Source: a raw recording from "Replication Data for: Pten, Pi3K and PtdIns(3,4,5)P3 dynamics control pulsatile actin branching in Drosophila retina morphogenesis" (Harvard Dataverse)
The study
The authors film living Drosophila retinas (pupal, inferred) by confocal microscopy, mostly one projected stack a minute for about an hour. They compare wild-type eyes with eyes altered in Pten, Pi3K or Rac, using reporters of junctions, F-actin, myosin II and signalling molecules. Pi3K makes the lipid PIP3; Pten removes it.

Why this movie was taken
It is one of many recordings, a wild-type eye with no recorded stimulus; its exact role is not stated, but it probably serves as a baseline. Grey is E-cadherin::GFP, marking adherens junctions. The view is face-on: each ommatidium has four cone cells inside two primary pigment cells, surrounded by lattice cells and bristles. There are 60 frames, deposited as frames 1-60; the interval is inferred to be 1 min. Pixel size and exact age are unknown. Frames are smoothed z projections, drift-corrected, so black margins are padding and depth is lost. The eye is curved and the imaged slab thin, so dark regions or fading may reflect focus or bleaching.

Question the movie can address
How do cell contacts and cell shapes behave over about an hour in a wild-type retina?

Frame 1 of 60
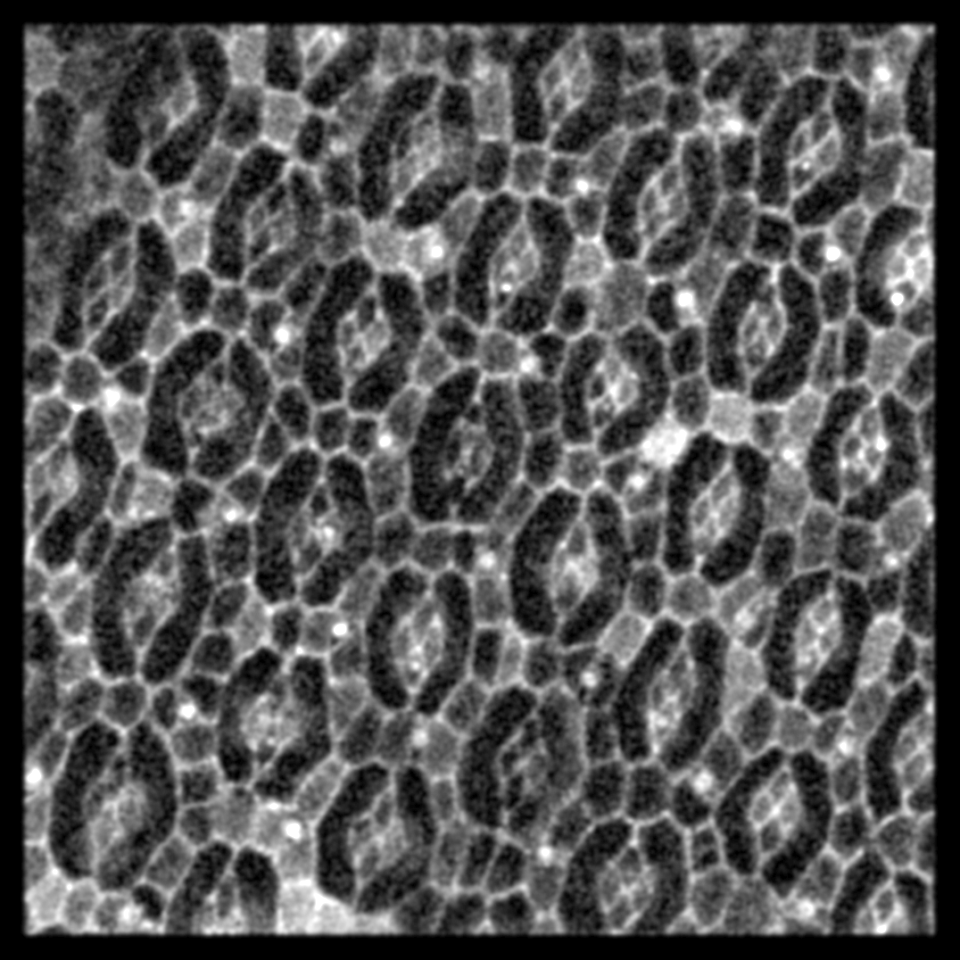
This is a pupal eye epithelium late in patterning, when E-cadherin junctions hold a repeating mosaic of cells together while those cells still pull on and adjust to one another. E-cadherin binds its partner on the neighbouring cell and couples through catenins to actomyosin, so each outlined contact is both an adhesive seam and a place where tension acts. Here, pairs of large, crescent-shaped primary pigment cells already meet end to end and enclose nearly every cone-cell cluster, so that enclosure step is essentially complete.

The lattice between ommatidia is less finished. Its cells range from rounded to narrow, and some lie side by side between neighbouring ommatidia where a mature lattice has a single secondary pigment cell. That suggests intercalation and removal of surplus cells are incomplete, placing the eye perhaps in the second quarter of pupal life. The compact bright spots recurring among lattice cells probably mark bristle groups. Some lattice cells have a brighter interior, which could reflect cytoplasmic or vesicular E-cadherin or their height in the projection.

In other epithelia, contacts shorten under actomyosin contraction and lengthen again as it relaxes. One frame cannot show this; the coming hour can test whether lattice contacts fluctuate, exchange neighbours or hold steady.

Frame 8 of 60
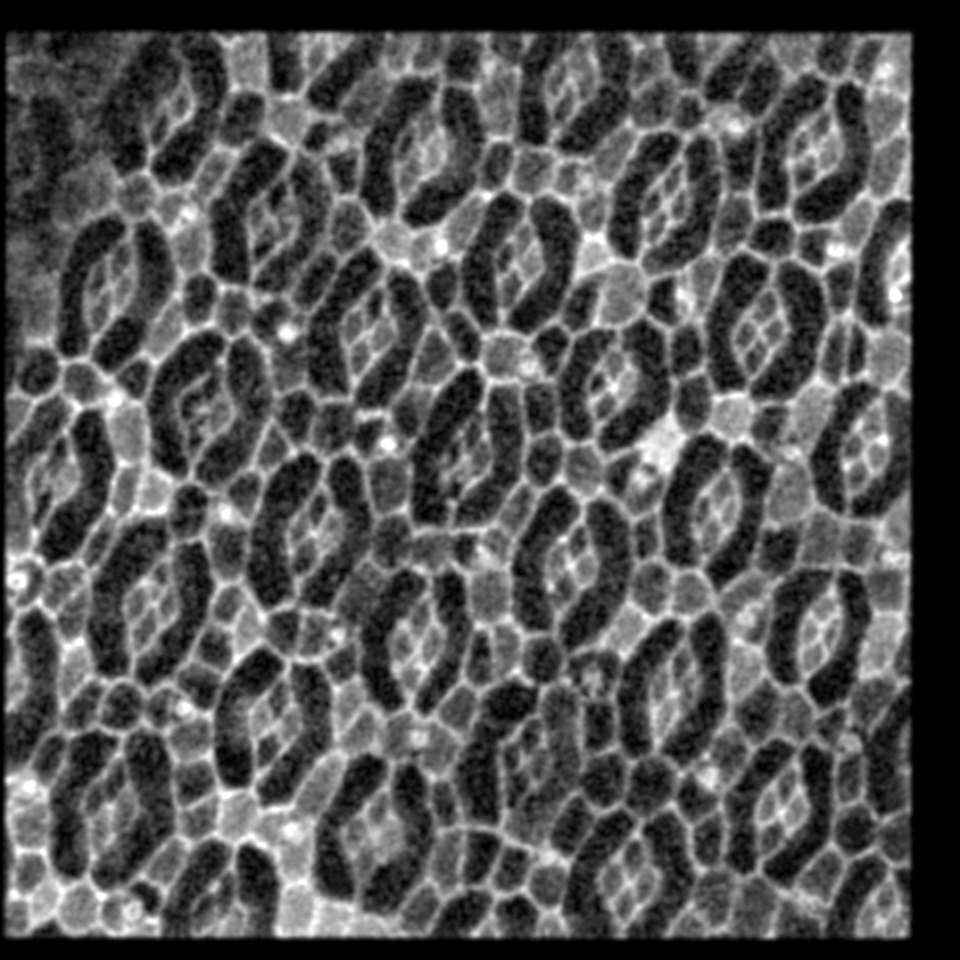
The mosaic holds its organisation over these roughly seven minutes: each primary pigment pair stays closed around its cone cells, and I can follow no clear neighbour exchange or cell loss among the lattice cells. Some lattice cells look slightly rounder or narrower, but these differences are too small to separate from a change in depth.

That depth change is informative. Early on, dense E-cadherin clusters briefly light up beneath many cone-cell groups almost together, then give way to crisp outlines of the four cone cells. Such synchrony argues for a focal shift rather than junctions assembling. The clusters are probably photoreceptor adherens junctions, which at this stage lie below the cone cells. Several bristle spots also become less compact and some look ring-like, perhaps as more superficial junctions of the bristle group come into view.

Stable topology does not mean static junctions; contacts may still fluctuate, and comparing frames at this sharper level should test that better.

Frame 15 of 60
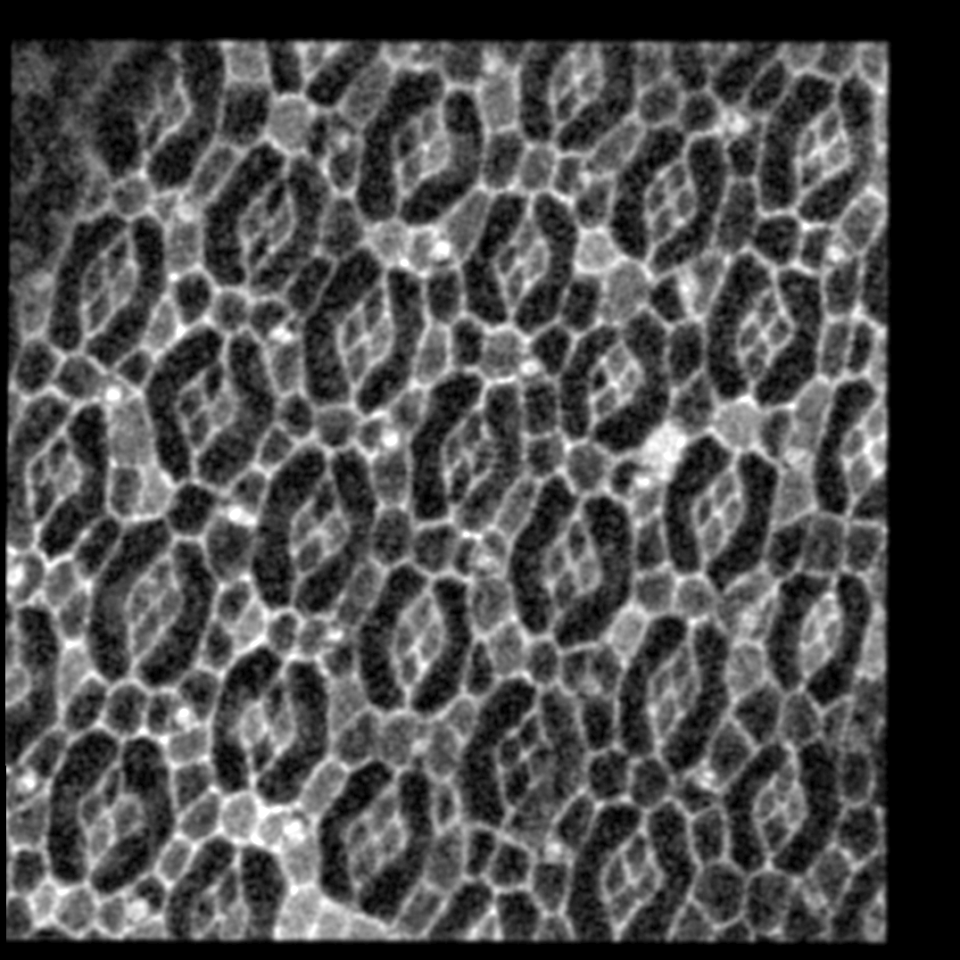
The lattice is starting to exchange neighbours locally, while the primary pigment rings stay closed. In one row between two ommatidia, a dark lattice cell lets go of one flanking primary pigment cell by about frame 10, and a paler lattice cell beneath it gains contact with the cell above by about frame 13. In another row, a pale cell likewise gains a short contact with the tall lattice cell above it, as its narrow neighbour's small contact with the far primary pigment cell closes. Each is a four-cell exchange: one junction shrinks to a point and another opens across it. In other retinal work, adhesion to primary pigment cells is favoured over adhesion among lattice cells, which guides such moves (PMC8180261); neither adhesion bias nor myosin is labelled here.

Not every unfinished part moves. Two narrow cells beside one ommatidium remain side by side throughout. In most readable ommatidia the four cone cells meet almost at a point, the four-way stage of their own slow exchange.

One lattice cell stays filled with strong signal in every frame, so that is a lasting property of the cell, perhaps more internal E-cadherin or a different height, and not evidence by itself that it is dying.

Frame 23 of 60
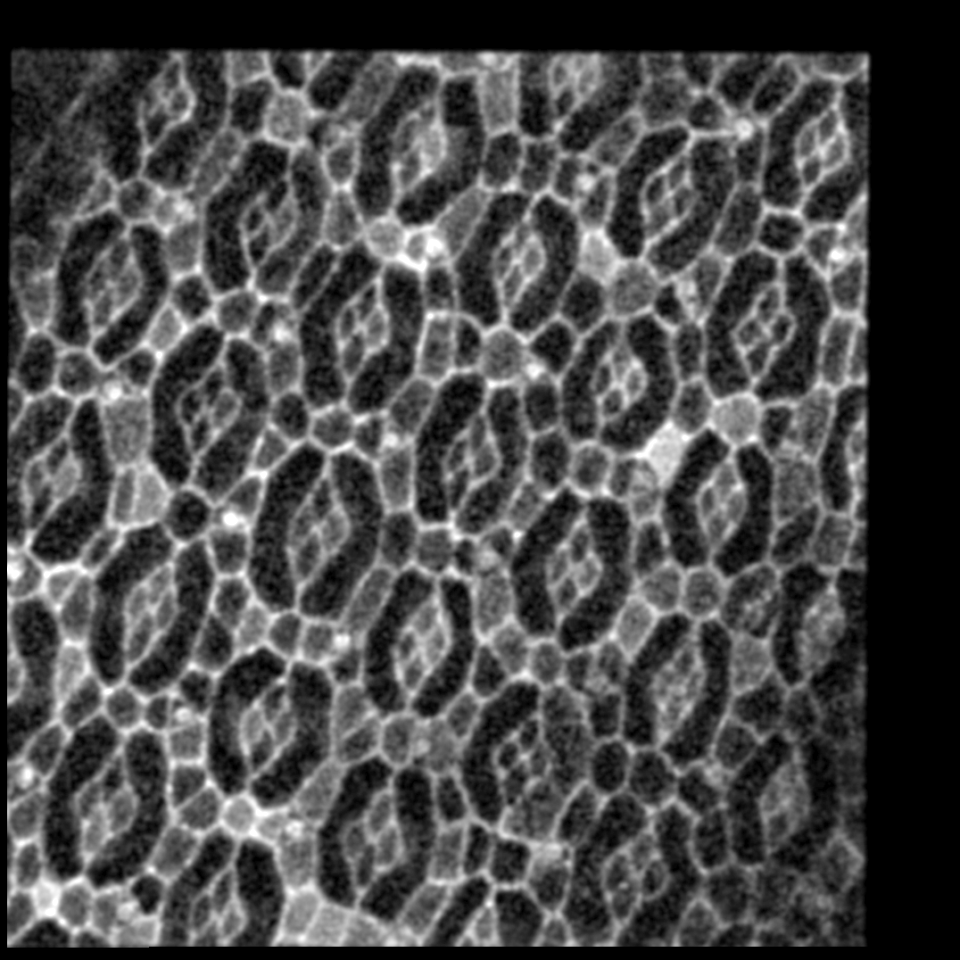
A lattice neighbour exchange now completes in one row. The dark cell that touched the cell above shrinks that contact to nothing by about frame 22, and the paler cell beside it takes over the end of that neighbour, leaving it poised to span the gap between the two flanking primary pigment cells. The dark cell is pushed to one side and loses some apical area. So the lattice is not locked: within about a quarter of an hour one cell has replaced another as its neighbour's partner. Shrinking a junction to a point usually needs higher tension or lower adhesion there, but neither is measured.

Other paired narrow cells between ommatidia still lie side by side, so this is a local event. The primary pigment rings stay closed, consistent with strong adhesion around the cone cells.

The persistently bright lattice cell keeps a broad, angular outline with neighbours on all sides. A cell being eliminated would be expected to shrink its apical face, so nothing here suggests it is leaving. The bristle group beside it changes from a compact spot to a ring-like outline; this could be a real rearrangement, but a different depth of the group is equally plausible.

Toward one edge, cone-cell outlines blur and the lattice dims together, probably through local tilt out of the imaged slab rather than junction loss.

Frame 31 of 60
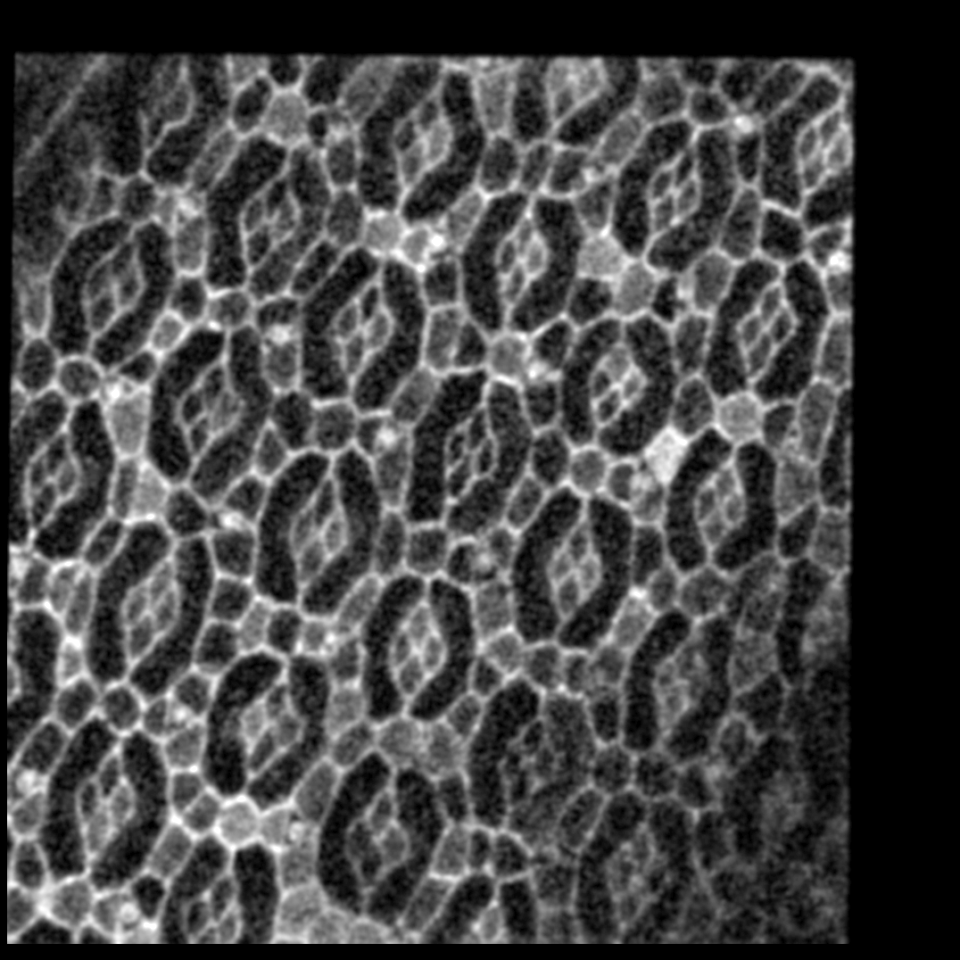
Two lattice rows are now rewiring. In the completed exchange, a new junction opens between the pale cell and the primary pigment cell across from it and lengthens to about half an ordinary lattice contact. In the other row, the pale member of a side-by-side pair loses its short contact with the tall lattice cell by about frame 25; its narrow partner then meets the far primary pigment cell along a junction that keeps growing. Here the earlier small exchange has run backwards. In both rows a lattice-primary contact grows where a lattice-lattice contact was lost, as expected if adhesion to primary pigment cells is favoured (PMC8180261).

Elsewhere cells only change area. Near a bristle group, a broad rounded cell narrows by the end, while the lattice cell across the group widens somewhat. Unequal contractile tension is a likely cause, although depth around the bristle may contribute.

One cone-cell quartet shifts too: its polar and equatorial cells, which met almost at a point, now share a short junction. In other work this exchange takes about ten hours and depends little on myosin (PMC8180261).

The persistently bright cell keeps its broad face. The spreading dim corner most likely reflects deeper tilt out of the imaged slab, so contacts there can no longer be judged.

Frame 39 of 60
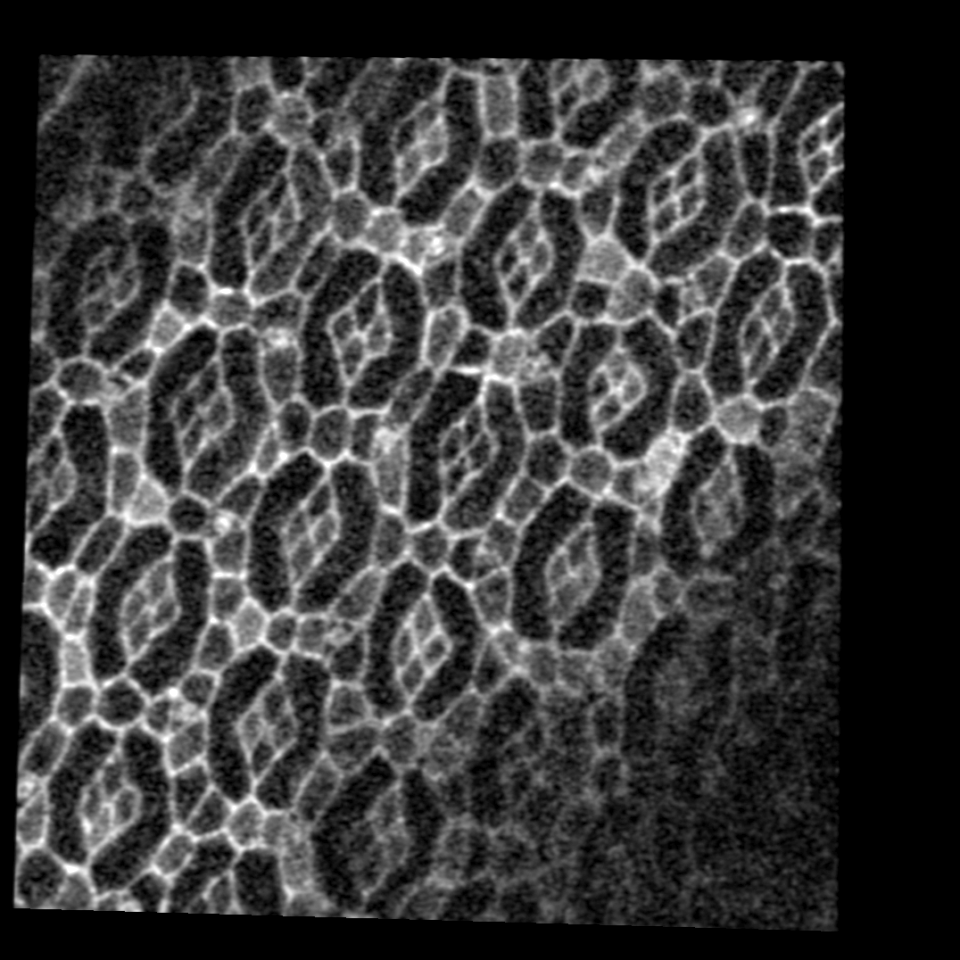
A side-by-side lattice pair is turning into single file. The narrow cell's new junction with the far primary pigment cell keeps lengthening, and by about frame 34 its opposite end has let go of the primary pigment cell below. Its paler partner is displaced toward the corner between ommatidia. This is how a double row can become a single row without losing a cell. In the other rewired row, the pale cell's new junction with the primary pigment cell also lengthens, so that exchange is holding. Tension and selective adhesion could both contribute; neither is reported here.

Other lattice cells trade apical area without changing partners. In a row between ommatidia, a cell squeezed between two partners widens while the cell on one side shrinks. Opposite changes in touching cells argue against a uniform focal shift.

One contact, between a lattice cell and a primary pigment cell, becomes more strongly outlined over the last few minutes as the lattice cell narrows. E-cadherin may be concentrating there as the junction reshapes, though the membrane's depth could also change its signal.

The persistently bright cell dims by about a tenth but stays about as wide. It borders the region fading out of the slab, so depth explains this better than constriction.

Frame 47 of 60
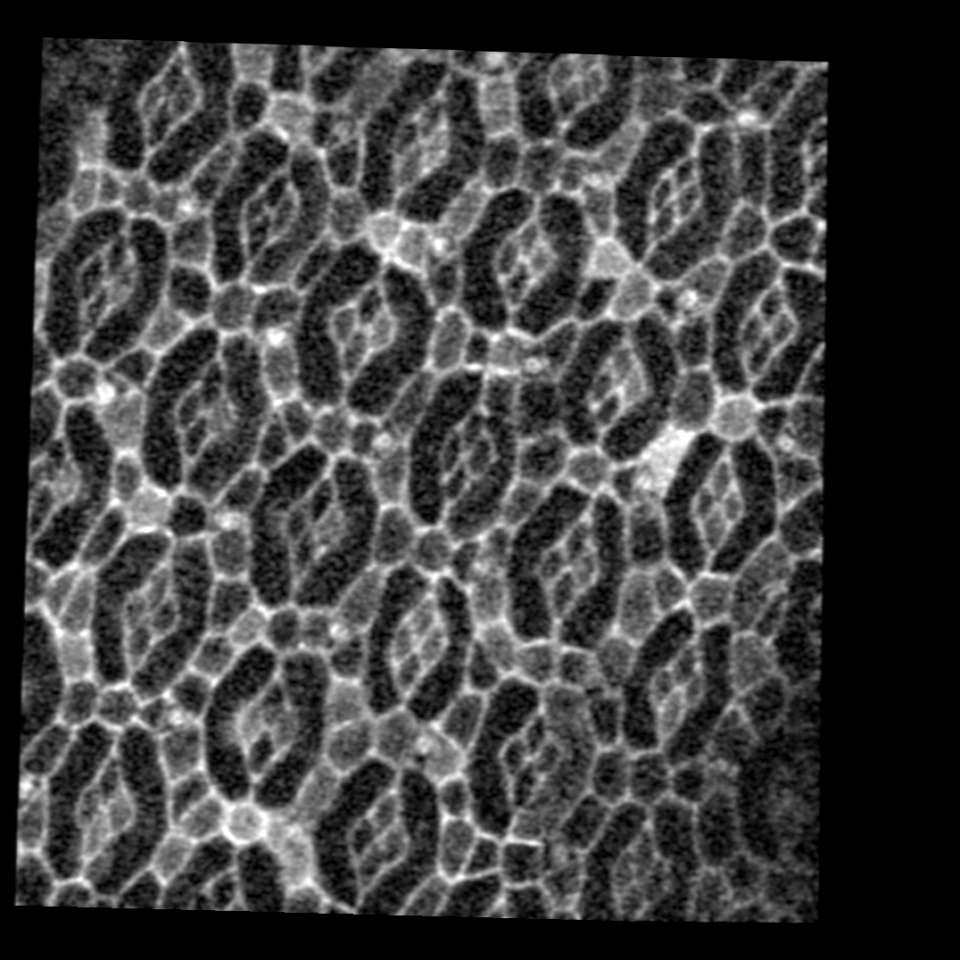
The mosaic in the corner that had faded was intact all along. Between frames 40 and 41, a single frame, closed primary pigment pairs, cone-cell quartets and lattice cells reappear there together. Junctions could not reassemble across so many cells in about a minute, so this is a refocus, and it confirms that the earlier fading was tilt rather than E-cadherin loss. The corner's far edge is already dimming again.

The same shift makes many bristle groups compact and bright again, which favours depth over rearrangement for their earlier ring-like look. The persistently bright lattice cell regains its strong fill in the same frame, so its dimming was a depth effect.

In the well-focused part, the former side-by-side pair completes its rearrangement. The paler cell gains a junction with the lattice cell on the far side of the row, first seen just before the refocus and longer after it, and its narrow partner now sits above it, with its junction to the far primary pigment cell still lengthening. Two cells that shared the row's width are now nearly end to end.

One primary pigment cell in the recovered region stays paler inside than its partner, perhaps from more cytoplasmic reporter or a different height. Because the refocus alters apparent outlines, I would not read sudden shape differences across it as contraction.

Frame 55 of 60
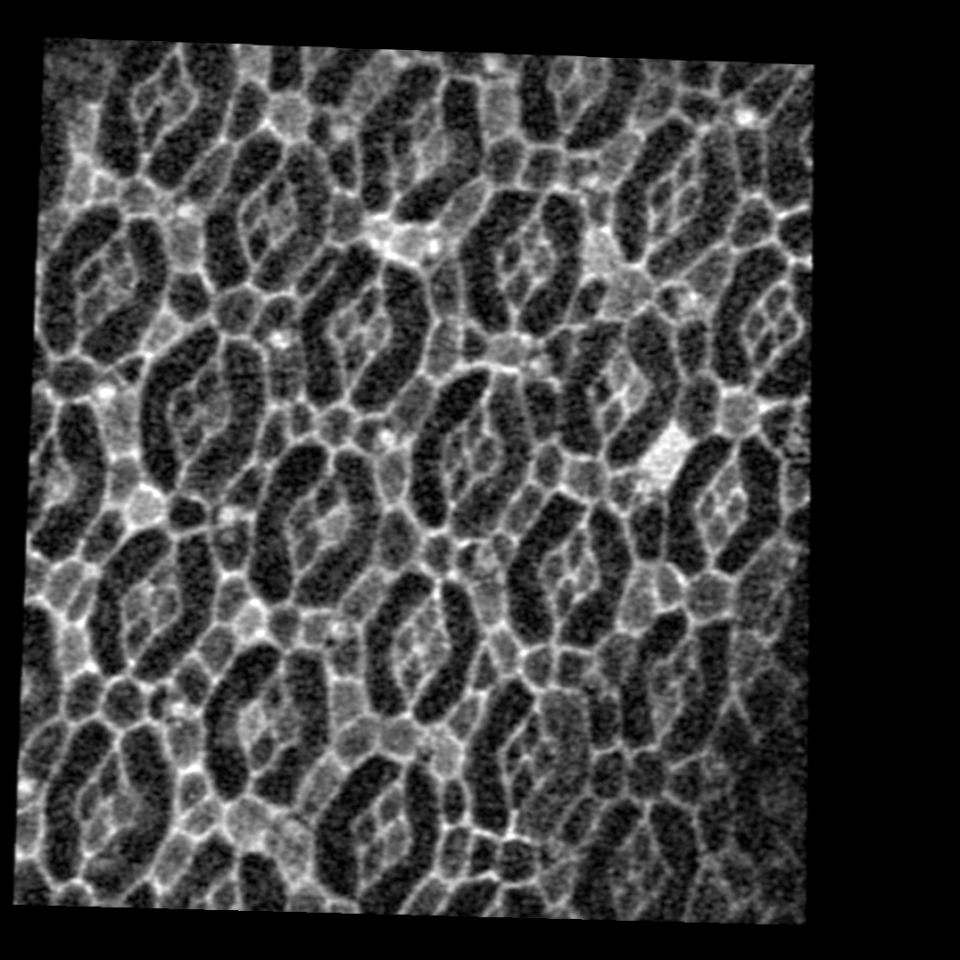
One completed exchange begins to run backwards. In the row where a pale lattice cell had wedged itself against the far primary pigment cell, that new junction shrinks over these minutes to about a third of its length, bringing the displaced dark cell back toward its former neighbour. The dark cell has lost almost half its starting apical area but remains distinct. The other rearranged pair stays in single file, so an exchange can either persist or reverse.

Lattice cells also redistribute apical area. In a row squeezed between two ommatidia, rounded pale cells beside a bristle group flatten over several minutes and their outlines strengthen. In another row, a pale cell whose face had roughly halved since the first third of the movie widens again. That pairing could mean contacts under tension are shortening in one row while others relax, although a local depth change could produce part of it.

Elsewhere, a primary pigment cell looks broader and the lattice cells along its flank narrower. Area may be shifting between these cell types too, but focus may add to that difference.

The flattened cells stay distinct, and I can follow no clear loss. The persistently bright cell remains in place with a broad face, which still argues against its elimination.

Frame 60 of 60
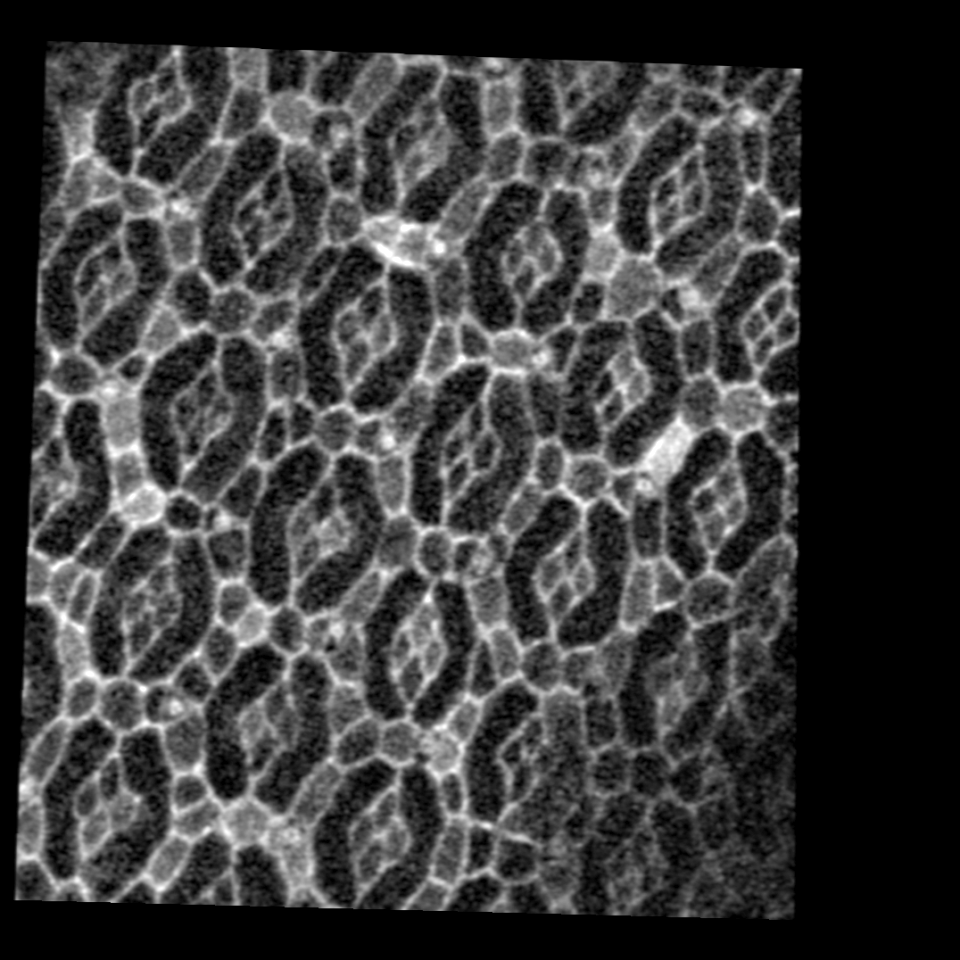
The lattice ends the hour with a neighbour exchange reversing. The new junction between a pale lattice cell and the primary pigment cell beside it closes by about frame 58, and the displaced dark cell touches its former neighbour again, only briefly so far. That exchange therefore lasted about 35 minutes. The other rearranged pair keeps its single file, with its new junctions still open.

Area changes continue without partner change. At a corner, a pale triangular cell ends smaller while the cell touching it becomes broader and rounder. Opposite changes across a shared contact suggest local shifts in tension. Actomyosin pulsing is a plausible driver, but myosin is not labelled and no rhythm is clear.

The persistently bright cell keeps about the same width, so I see no evidence of elimination.

Over the hour, well-focused lattice contacts repeatedly lengthen and shorten, and nearly all reverse at least once. Most of these swings keep partners; in two rows, contacts closed and others opened. The resolvable primary pigment rings stay closed, and most cone-cell quartets stay near a four-way meeting. I followed no cell loss. In this wild-type eye, fluctuating E-cadherin contacts thus allow occasional exchanges, some lasting and some not.

